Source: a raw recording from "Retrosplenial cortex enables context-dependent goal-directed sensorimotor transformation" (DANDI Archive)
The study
Thirsty head-fixed mice learn to lick for water within 1 s of a 3 ms deflection of one whisker, but only during one of two background noises, which alternate every 20 trials. Licking after a 10 ms tone is always rewarded. The authors ask how context changes the flow of cortical activity from sensation to movement.

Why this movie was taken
It is one excerpt of many sessions, not chosen for what it shows. The awake mouse's left dorsal cortex is imaged through the skull. GCaMP6f in layer 2/3 excitatory neurons (line inferred) brightens with population calcium; single cells are not resolved. The single panel shows dF/F minus each pixel's 25th percentile, from -3.0% (black) to +5.3% (white). Anterior is right, lateral up, midline at the bottom; the top right corner is outside the brain and can flicker. Approximate positions (x from left, y from top, %): whisker S1 (36,42), whisker S2 (34,26), auditory (26,18), tongue/jaw S1 (61,41), tongue/jaw M1 (74,52), anterolateral motor (80,66), whisker M1/M2 (70,81), retrosplenial (43,90). 200 frames, 0.15 s apart, each averaging 15 raw frames. Brown noise, whisker unrewarded: whisker deflection at 2.9 s; no-stimulus trials at 13.8 and 26.9 s; no lick response in any. Other movements are unlisted. Blood volume, motion and bleaching are uncorrected.

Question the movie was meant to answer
Does cortical brightness change around the whisker deflection or at other times in this unrewarded context, and if so where and when?

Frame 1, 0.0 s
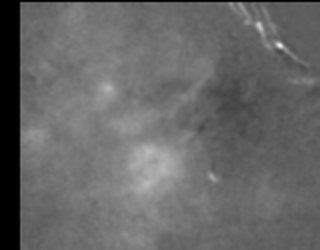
The dorsal cortex here works as a linked set of sensory and motor areas, seen through the skull as summed calcium from layer 2/3 excitatory neurons, since GCaMP6f brightens when local populations fire. Whisker touch normally travels via brainstem and thalamus to the contralateral whisker S1, then within tens of milliseconds to whisker S2 and whisker motor cortex. When touch predicts water, activity can go on to recruit the tongue/jaw and anterolateral motor areas that drive licking. In this context the same touch earns nothing, so the deflection at 2.9 s tests how far the signal spreads when no lick follows.

Nearly three seconds before that stimulus, the cortex is already unevenly active. The strongest patch lies medial to whisker S1, between it and retrosplenial cortex, probably in trunk/hindlimb somatosensory or adjoining parietal cortex. Weaker patches sit near whisker S1 and S2, while the tongue/jaw and anterolateral motor areas are dim, giving no sign of lick-related activity. Body or limb movement could explain the medial patch, as could spontaneous activity; one frame cannot decide. The thin diagonal streaks probably follow blood vessels, where blood volume or motion changes brightness without neuronal firing.

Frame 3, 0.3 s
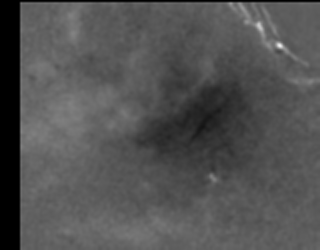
The local populations medial to whisker S1 have stopped firing together: their patch fades at the first 0.15 s step and is almost gone by 0.3 s. GCaMP6f signals fall over a few hundred milliseconds once spiking drops, so this looks like the tail of a brief burst, and it is faster than blood volume alone usually changes. Whether movement or spontaneous activity drove the burst is still open.

The quieting is broad but uneven. Tongue/jaw S1 falls below its own baseline, and the low zone extends back and medially to the edge of whisker S1, while posterolateral cortex and a faint band near retrosplenial cortex stay slightly brighter. This is probably a synchronised lull in excitatory firing, as occurs spontaneously in quiet wakefulness. A dark line sharpening inside the low zone, probably a vessel, suggests that blood absorption or motion adds to the dip. No stimulus has occurred, so ongoing fluctuations of 2–3% set the background for judging the whisker response.

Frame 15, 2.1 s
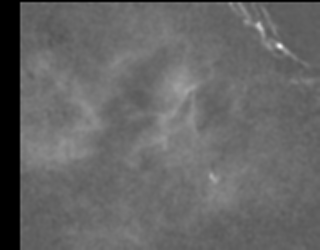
The cortex comes out of its lull before any whisker stimulus. The low zone first extends posteromedially from tongue/jaw S1, then lifts over most of the cortex between 0.9 and 1.2 s, so excitatory populations probably resume firing together. By 1.8 s a diffuse patch appears between whisker S1 and tongue/jaw S1, perhaps in the face or anterior whisker representation, and it persists at 2.1 s. Small facial movements or spontaneous activity could drive it. By 2.1 s posterior cortex behind whisker S1, probably visual or parietal, is also brighter, while whisker S1 itself stays comparatively dim.

Blood vessels contribute too. As the dark line fades, a branching tree brightens from 0.9 s and persists, as expected if these vessels constrict and absorb less light, though brain motion could also expose their edges. My earlier lull reading is therefore less secure, because part of the dip may have been blood volume. The coming deflection arrives on a shifting baseline.

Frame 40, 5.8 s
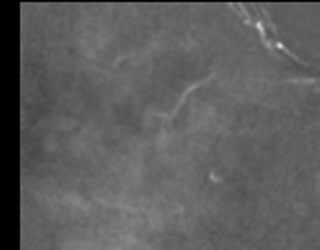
Cortex anterolateral to whisker S1 and medial frontal cortex fire together just before the whisker moves. Both patches rise at 2.4 s; the lateral one peaks near 4.7% at 2.6 s and the frontal one, in or beside whisker M1/M2, near 3% at 2.7 s. Self-generated whisking or facial movement could co-activate these areas, as could spontaneous activity; they cannot be a response to the deflection, and both are already falling in the frame that spans it.

At 3.0 s, the first step after the deflection, whisker S1 rises by about 0.75% in a small focus while the lateral patch keeps fading; the focus is gone by 3.3 s. Its place, timing and spread resemble this mouse's response to the same deflection in another session, although a few spontaneous steps are as large. Touch therefore probably reached whisker S1, weakly and briefly. A broader patch in posterior, probably visual, cortex strengthens from 2.9 s and lasts past 3.9 s; its cause is unclear.

Cortex anterolateral to whisker S1 dips from 3.2 s, probably from reduced firing, since the neighbouring artery is still bright rather than darkening. Tongue/jaw S1 and probable forelimb cortex recover weakly, by about 1%, at 4.4-5.3 s, but tongue/jaw M1 and anterolateral motor cortex fall through the 1 s response window, in keeping with no lick.

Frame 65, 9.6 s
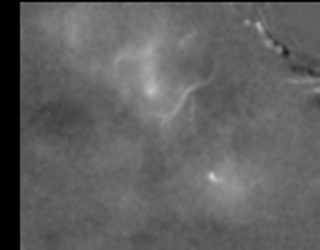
The somatosensory map runs through a series of bursts with no stimulus or lick. At 6.5 s a small population between whisker S1 and S2 fires while tongue/jaw S1 dips, and by 6.8-7.0 s activity centres between whisker S1 and tongue/jaw S1. The strongest burst follows at 8.0 s: probable forelimb S1 reaches about 3.6%, joined by cortex at whisker S1's medial border, which takes over the peak at 8.1 s. Limb or postural movement would fit, as would spontaneous activity. By 8.4 s the burst has shrunk to foci beside whisker S1 and at tongue/jaw S1, the latter lasting to 8.9 s, while posterior cortex darkens. By 9.0 s the foci have collapsed, faster than blood volume alone usually changes.

From 9.5 s a strip anterolateral to whisker S1 fires together with whisker M1/M2, and by 9.6 s a weaker patch near auditory cortex joins. This resembles the pairing before the deflection, supporting a recurring internally driven or self-generated pattern. Reciprocal S1-M1 connections could link the two areas; whisking, facial or postural movement probably contributes. Anterolateral motor cortex shows no comparable focus, so the tongue/jaw activity need not signal licking.

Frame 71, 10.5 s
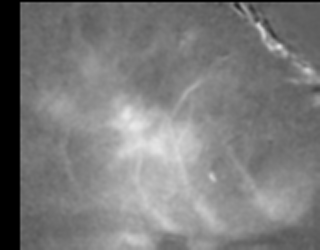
The sensory cortex passes activity from one body-map region to the next within a second, with no stimulus. At 9.8 s populations between whisker S1 and tongue/jaw S1 fire with a weaker arc near whisker S2, dip at 9.9 s, then surge at 10.1 s. A frontal patch rises with them and now reaches from whisker M1/M2 to anterolateral motor cortex, where it lingers at 10.2 s, so that region is no longer silent as it was at 9.6 s. By 10.2 s the lateral burst has lost about two thirds of its signal in one step. That is near the limit of GCaMP6f decay, and the neighbouring artery stays bright, so spiking must have stopped abruptly.

Whisker S1, at its medial side, then fires focally, alongside posterior, probably visual, cortex and a brief retrosplenial patch. At 10.5 s activity expands medially into probable limb and trunk cortex and reappears in medial frontal cortex.

This order could reflect facial movement or whisking leading into body movement. New vessel streaks and an altered skull edge at 10.5 s suggest the brain shifted, supporting movement but inflating some of the brightening.

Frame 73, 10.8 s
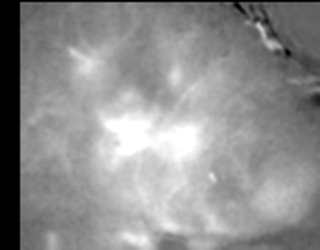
The somatosensory cortex now fires in its strongest burst of this interval, and the activity moves medially, away from whisker S1. At 10.7 s the focus at whisker S1's medial border passes the 5.3% ceiling. By 10.8 s it has doubled its area medially, probably into trunk or hindlimb cortex, while whisker S1 itself levels off near 3.4%. A second population farther forward, probably forelimb S1, reaches the ceiling one step later. Two separate foci suggest that distinct body regions are recruited together, as limb or postural movement would do; spontaneous activity remains possible.

The frontal patch anterior to whisker M1/M2 persists and broadens, consistent with sensory-motor coupling. A focus near auditory cortex and whisker S2 also grows, though its sharp streak suggests a vessel contributes. Tongue/jaw S1 and anterolateral motor cortex brighten only diffusely, with no lick-like focus.

Changing vessel lines and the skull edge still indicate brain motion, but displacement alone would not readily produce two compact, growing foci, so calcium probably dominates there.

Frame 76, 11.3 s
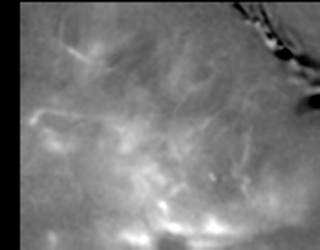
The limb-related sensory populations cut their firing almost together, and activity shifts toward the midline. At 10.9 s the probable forelimb focus still grows while the focus beside whisker S1 begins to shrink, so the posterior one leads slightly. Both then drop below the ceiling within one 0.15 s step and have fallen to about 2.5-3.5% by 11.3 s, dimmed but not silent. Such a fall requires spiking to have dropped abruptly, but lateral and anterior cortex darken too and the lateral artery begins to look darker than its surroundings, so blood drawn in by the burst probably adds absorption.

As they fade, a patch medial to and between them brightens at 11.1 s and outlasts them. It is a better candidate for hindlimb or trunk cortex, so my 10.8 s label for the posterior focus is less certain. A small posterior, probably visual, patch also persists. The frontal patch sharpens at 10.9 s, then weakens, so motor-area activity subsides slightly later than at the posterior focus.

Brighter vessel outlines and a darker skull edge suggest further brain displacement, supporting body movement; the sharp midline patches may therefore be partly vascular. No lick-like focus appears.

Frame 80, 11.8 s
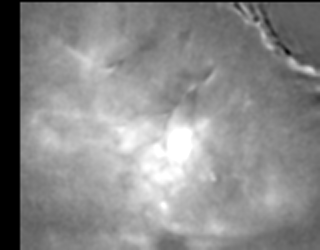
The limb-related sensory cortex surges again within half a second of its partial fall, this time with its peak in probable forelimb S1. The medial neighbour, probably hindlimb or trunk cortex, stands out first at 11.4 s and is overtaken at 11.6 s. The forelimb population meanwhile becomes compact, passes the ceiling at 11.7 s and enlarges at 11.8 s, when the medial population surges too. Spiking is probably being renewed faster than GCaMP6f can clear. Repeated limb or postural movement, with sensory feedback from successive body parts, would fit, though no behaviour is visible and spontaneous activity could also do this.

The patch beside whisker S1 brightens more modestly. The frontal patch anterior to whisker M1/M2 rises by about 1%, but so does the cortex as a whole, so this burst lacks the distinct frontal focus of the 10.8 s burst. Tongue/jaw S1 and anterolateral motor cortex show no lick-like focus.

The midline patches fade just as the skull edge switches from dark to bright, strengthening the view that brain displacement produced much of them.

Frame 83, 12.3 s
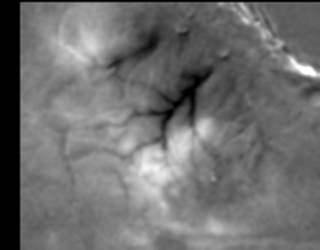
The limb-related sensory cortex completes its second burst, and the blood supply now visibly responds. At 12.0 s the medial population, probably hindlimb or trunk cortex, joins the forelimb focus above the ceiling, with a compact focus beside whisker S1 still near 5%. A small neighbour anterior to the forelimb focus brightens at 12.2 s. By 12.3 s the large foci have dropped below the ceiling but remain bright, so firing has probably eased.

Meanwhile a branching vessel tree darkens steeply, in its anterolateral trunk and fine branches and in a second trunk beside auditory cortex, probably middle cerebral artery branches. Darkening along whole vessels, without paired bright and dark edges, fits dilation and greater blood absorption better than displacement. A mouse of the same study carrying calcium-insensitive GFP shows a similar darkening tree one to three seconds after licking starts. Here the steep phase comes one and a half to two seconds after the 10.5 s expansion of firing, as expected for neurovascular coupling, though arousal or movement can also dilate arteries. Dimming around tongue/jaw S1 and whisker S1 therefore cannot be read as silencing alone.

Cortex near auditory cortex brightens against this trend, suggesting local firing, while the frontal patch fades.

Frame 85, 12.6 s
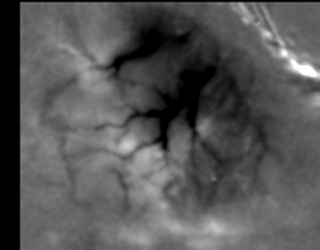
Blood filling of the lateral cortex now outpaces the neural signal. The probable middle cerebral artery branches keep darkening over both 0.15 s steps, and so does the second trunk beside auditory cortex, in parallel. The trunks reach the -3% floor and look wider, though clipping and light scattered in the skull prevent reading true diameter. A dark haze spreads across the anterolateral tissue between them, probably as smaller vessels fill too. The darkening extends beyond the limb foci, so dilation probably spread upstream to the feeding arteries, or arousal or movement dilated the whole territory.

The forelimb, hindlimb/trunk and anterior neighbouring foci dim steadily, with firing probably falling while blood hides some remaining fluorescence. The small focus beside whisker S1 instead holds or slightly brightens, so its neurons are probably still firing. The auditory focus fades, leaving a patch posterior to whisker S2. Midline patches persist, perhaps because that cortex has a different arterial supply. Darkness over tongue/jaw S1 and anterolateral motor cortex cannot be taken as inhibition.

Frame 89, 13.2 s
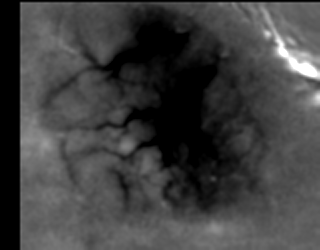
The blood response spreads from the arteries into the tissue they feed. Around the probable middle cerebral artery trunks, the cortex between whisker S1 and tongue/jaw S1 merges into one zone at the -3% floor. The zone then advances medially through the probable forelimb focus, swallowing the tissue between the two main branches by 13.2 s. Dilating arterioles and filling capillaries would do this, although scattered light blurs vessel into tissue and clipping hides how deep the dip goes.

Some neurons still fire against this trend. The probable hindlimb/trunk population brightens briefly at 12.9 s, so my account of its steady dimming holds only until then; it falls at the next step. The focus beside whisker S1 holds through 13.1 s, then fades at 13.2 s. Their local rise or persistence amid darkening supports calcium, and their loss probably combines reduced spiking with absorption. The midline patches also fade. The no-stimulus trial at 13.8 s will therefore probably begin in a blood-driven trough, a poor baseline for judging activity.

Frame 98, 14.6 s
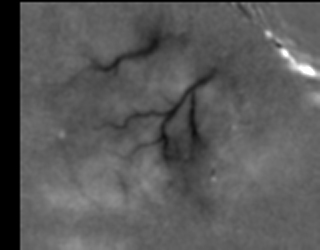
The arteries relax and the cortex between them recovers, although the tissue clears first. Darkness deepens until 13.5 s, when the remaining focus beside whisker S1 and the limb patches largely disappear, then begins to lift at 13.7 s. By 13.8 s most of the tissue haze is gone, exposing the arterial tree, whose branches narrow and fade through 14.6 s as absorption declines. The trunks may only seem to lag because they were far below the display floor. Even so, such abrupt tissue clearing probably includes renewed firing, so my blood-only reading of the trough was too strong; a lull in spiking may have deepened it.

The recovery starts before the no-stimulus trial at 13.8 s, so that trial did not trigger it. Anterolateral motor cortex brightens weakly at 14.4-14.6 s, to about 1%, during a rise shared by most of the cortex, which does not look like the recruitment that drives a lick. Posterior cortex behind whisker S1 dims separately at 14.1-14.4 s, then clears as a diffuse posteromedial patch, probably parietal or visual cortex, brightens at 14.6 s alongside a fainter one near retrosplenial cortex. Calcium probably contributes there, since neighbouring arteries are only fading gradually.

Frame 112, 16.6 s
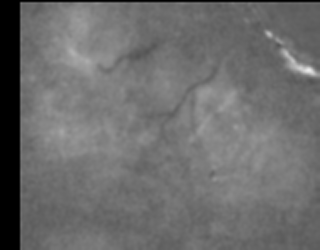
Limb cortex and then whisker S1 fire briefly, the area falls into a second lull, then recovers as its arteries relax. Probable hindlimb/trunk cortex peaks first, at 14.7 s, and whisker S1 one step later, at 14.8 s, with cortex beside it and a patch near auditory cortex. No deflection occurs, so movement or spontaneous activity is likelier than touch. By 15.3 s this has faded, and a dark zone then deepens between whisker S1 and probable forelimb cortex, greatest at 15.5-15.6 s. Because the lateral artery is fading throughout, reduced spiking probably contributes, supporting the lull suspected earlier, though capillary blood could also darken tissue.

Posterior, probably visual, cortex stays active through the lull, and a posteromedial patch fires at 15.9 s. By 16.4 s activity appears beside whisker S1, near auditory cortex and from tongue/jaw S1 into tongue/jaw M1, persisting diffusely at 16.6 s. Orofacial movement could explain the anterior activity; fading blood absorption may exaggerate it, and it does not establish licking.

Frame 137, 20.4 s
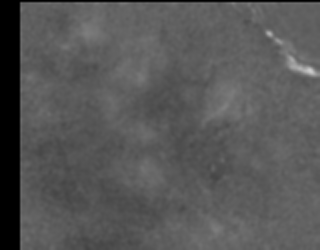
Whisker sensory and motor cortex fire together again with no deflection. At 17.2 s a focus lies in whisker S1, a second anterolateral to it, and a patch near whisker M1/M2. The M1/M2 focus sharpens by 17.9 s as the activity near whisker S1 gives way to a diffuse lateral patch toward S2, while the cortex just medial darkens. This resembles the pairings at 2.7 and 9.6 s and fits self-generated whisking or spontaneous S1-M1 coupling.

At 18.6 s much of the network is active: visual, auditory and retrosplenial cortex, a focus between whisker S1 and S2, and tissue near tongue/jaw S1. The medial somatosensory cortex stays comparatively dim. An arousal change or movement could drive this. Visual cortex outlasts the rest, through 19.8 s, when foci reappear at whisker S1.

By 20.4 s most populations are quiet. The arteries have largely faded, so reduced firing probably dominates, though diffuse capillary absorption remains possible. No compact anterolateral motor focus appears.

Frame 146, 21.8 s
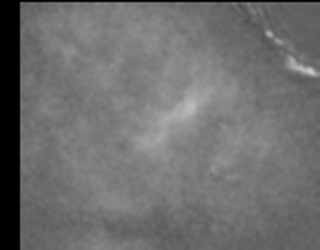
Whisker sensory and motor cortex fire as a pair once more without a deflection, and then the lull gives way to widespread activity. After a dim state at 20.7 s, an arc of cells in whisker S1 and a compact population in whisker M1/M2 light up together by 20.9 s, both only about 1-1.5%, and both are fading at 21.0 s. This is a weaker repeat of the pairing seen before the deflection and near 9.6 s, but its sensory partner lies in whisker S1 itself, where the earlier ones lay anterolateral to it. It fits self-generated whisking or spontaneous exchange between reciprocally connected areas; their order is not resolved here.

A posteromedial, probably parietal or visual, patch follows at 21.0 s. Between 21.3 and 21.6 s most of the cortex brightens, suggesting an arousal change or movement. An oblique strip running from whisker S1's anteromedial border toward tongue/jaw S1 sharpens at 21.6 s and peaks in tongue/jaw S1, near 2.8%, at 21.8 s, probably in face or jaw cortex; much of it follows the lateral artery, so the vessel may shape it. Tongue/jaw M1 brightens diffusely, but anterolateral motor cortex stays dim. The skull edge barely changes, so movement is not established; falling blood absorption may inflate the broad rise.

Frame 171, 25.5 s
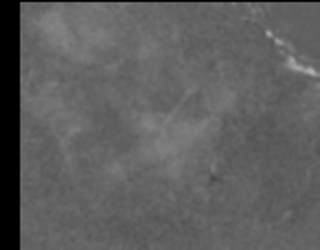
The limb-related somatosensory cortex fires in another strong burst without a stimulus. At 21.9 s it starts in whisker S1's medial border, peaks near 4% at 22.1 s there and in adjoining limb cortex, then extends by 22.4 s into a V through probable hindlimb/trunk cortex to probable forelimb S1, which is then strongest. The skull edge shifts during this burst, so limb or postural movement fits well; spontaneous activity remains possible. By 22.9 s those foci have collapsed, leaving weaker activity in anterior tongue/jaw S1 and posteromedial, probably visual, cortex.

Medial limb cortex then falls darkest at 23.3 s, about a second after the burst, and stays dim to 24.6 s, from reduced firing or local blood. At 23.7 s cortex anteromedial to whisker S1 is active with tongue/jaw M1 and whisker M1/M2, suggesting a broader sensory-motor pairing; orofacial movement could contribute, but no compact anterolateral motor focus signals licking. A small population at whisker S1's medial border and a lateral patch near S2 and auditory cortex are active at 24.3 s, then posterior, probably visual, cortex at 24.9 s. Most areas are quiet by 25.5 s.

The large arterial tree does not darken again. The earlier territory-wide dilation therefore probably needed longer firing or an arousal component.

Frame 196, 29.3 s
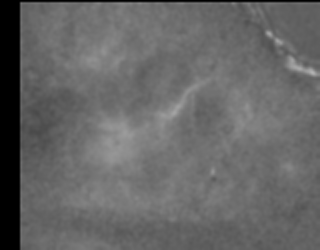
The face and whisker maps run through another unstimulated sequence, which reaches anterolateral motor cortex again. At 26.1 s populations in and around whisker S1 fire with a focus at its anterolateral edge; the strongest of this group follows at 26.3-26.4 s, a compact 2.4% burst at whisker S1's medial border. By 26.7 s activity has shifted to tongue/jaw S1, already active before the no-stimulus trial at 26.9 s. Posterior, probably visual, cortex peaks near 27.2 s, then whisker S1's medial border again at 27.9 s.

At 28.7 s a compact anterolateral motor focus appears with one lateral to tongue/jaw S1, probably in face cortex. It is only about 1.4%, weaker than the frontal patch that reached this area at 10.1-10.2 s. Orofacial movement would fit. It comes 1.8 s after the trial, outside a 1 s response window, so an unscored lick is possible. By 29.0 s frontal activity has moved back toward whisker M1/M2, and at 29.1 s cortex medial to whisker S1 fires strongly, near 2.7%, lasting with a patch near S2 at 29.3 s while posterior cortex is dim.

The lateral artery stays bright throughout, probably constricted and absorbing less, though the tongue/jaw focus lies along it and may be partly vascular.

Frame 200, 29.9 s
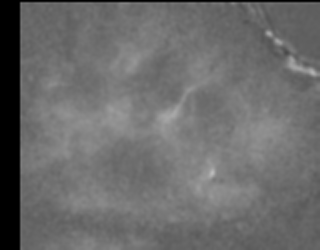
Whisker sensory and motor cortex end the excerpt active together, again without a deflection. The population medial to whisker S1 keeps quietening at 29.4 s, and by 29.6 s activity peaks lateral to tongue/jaw S1, probably in face cortex, with a weak arc running forward. As this fades, posterior, probably visual, cortex fires compactly at 29.7 s, reversing its earlier dimness. By 29.9 s that activity is broader and weaker, while foci appear in whisker S1 and near whisker S2, and whisker M1/M2 brightens in one step. Tongue/jaw M1, rising since 29.6 s, joins them.

Whisking with facial movement would fit, as would spontaneous S1-M1 exchange. The vessel stays bright, so the face and neighbouring foci along it may be partly vascular, but the separate, rapid patches favour calcium.

Over the whole excerpt the largest changes occur away from the deflection. Whisker S1 rises here, unstimulated, in one step as large as its rise at 3.0 s, so a single trial makes an evoked response likely but cannot prove it.

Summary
The dorsal cortex works as linked sensory and motor maps, whose layer 2/3 excitatory firing appears here as summed GCaMP6f signal. Activity waxed and waned before the 2.9 s deflection. Populations anterolateral to whisker S1 and near whisker M1/M2 fired together at 2.6-2.7 s and were already falling when the whisker moved. At 3.0 s whisker S1 rose briefly and weakly. Similar lateral-frontal pairings recurred without deflection, strongly at 9.6-10.1 s and weakly near 17.2, 20.9 and 29.9 s.

Limb-related cortex burst at 8.0 s, most strongly from 10.5 to 12.3 s, and again at 22.1 s. In the strongest sequence whisker S1's medial side fired at 10.4 s, then probable limb and trunk cortex peaked near 10.8 and again at 11.7-12.2 s. Limb or postural movement is a likely cause, supported by brain displacement at 10.5 s, but no behaviour is visible. Probable middle cerebral artery branches then darkened, as expected for dilation, and the tissue between them reached the display floor by 13.2 s. The tissue cleared around 13.8 s and the arteries faded later; most areas were quiet at 20.4 s. Smaller bursts continued to the end, including a brief anterolateral motor focus at 28.7 s.

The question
Yes at other times, and probably yes after the deflection. Brightness clearly changes without a stimulus: in somatosensory cortex medial and anterior to whisker S1 at 8.0, 10.5-12.3 and 22.1 s, as widespread vascular darkening at 12.0-13.7 s, and in smaller bursts across whisker, motor, visual and orofacial areas until 29.9 s. Around the deflection, lateral and frontal activity peaked at 2.6-2.7 s, before the stimulus. Whisker S1 then rose by about 0.75% at 3.0 s and was back by 3.3 s. The pattern matches this mouse's responses to the deflection in another session better than nearly all other steps in the movie, and the same place shows no such step in a calcium-insensitive GFP mouse. A few unstimulated steps are equally large, so the response is likely, not proven. Posterior cortex also brightened from 2.9 s. Tongue/jaw M1 and anterolateral motor cortex fell through the response window, consistent with no lick; in a related task, spread into these areas was confined to trials with licking [PMC8285666]. One unrewarded trial cannot show an effect of context or assign the later changes to touch.

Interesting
1. The same lateral artery is bright until about 10.5 s, darkest relative to its surroundings near 12.5 s and bright again after 22 s. It probably constricts and dilates, perhaps driven by firing plus arousal. A GFP mouse shows a similar darkening tree after licking, so I am confident of a vascular contribution, not of its cause. Isosbestic or reflectance imaging with pupil tracking would test it.

2. Limb-related populations burst twice within about 1.5 s, with the peak shifting between neighbouring foci (10.8-12.2 s). This could be sensory feedback from successive body parts. Confidence in calcium is moderate; in body-part identity, low. Paw and body video, plus somatotopic mapping in the same mouse, would test it.

3. Cortex anterolateral to whisker S1 brightens with whisker M1/M2 over the whole excerpt (correlation 0.55, above every time-shifted comparison), whereas whisker S1 itself does not (-0.17). The partner is therefore perhaps snout or anterior whisker cortex, as facial movement or whisking would recruit; exchange between sensory and motor cortex could also do it. The areas were chosen after seeing the pairings. Face and whisker video in more sessions, and silencing M1, would test it.

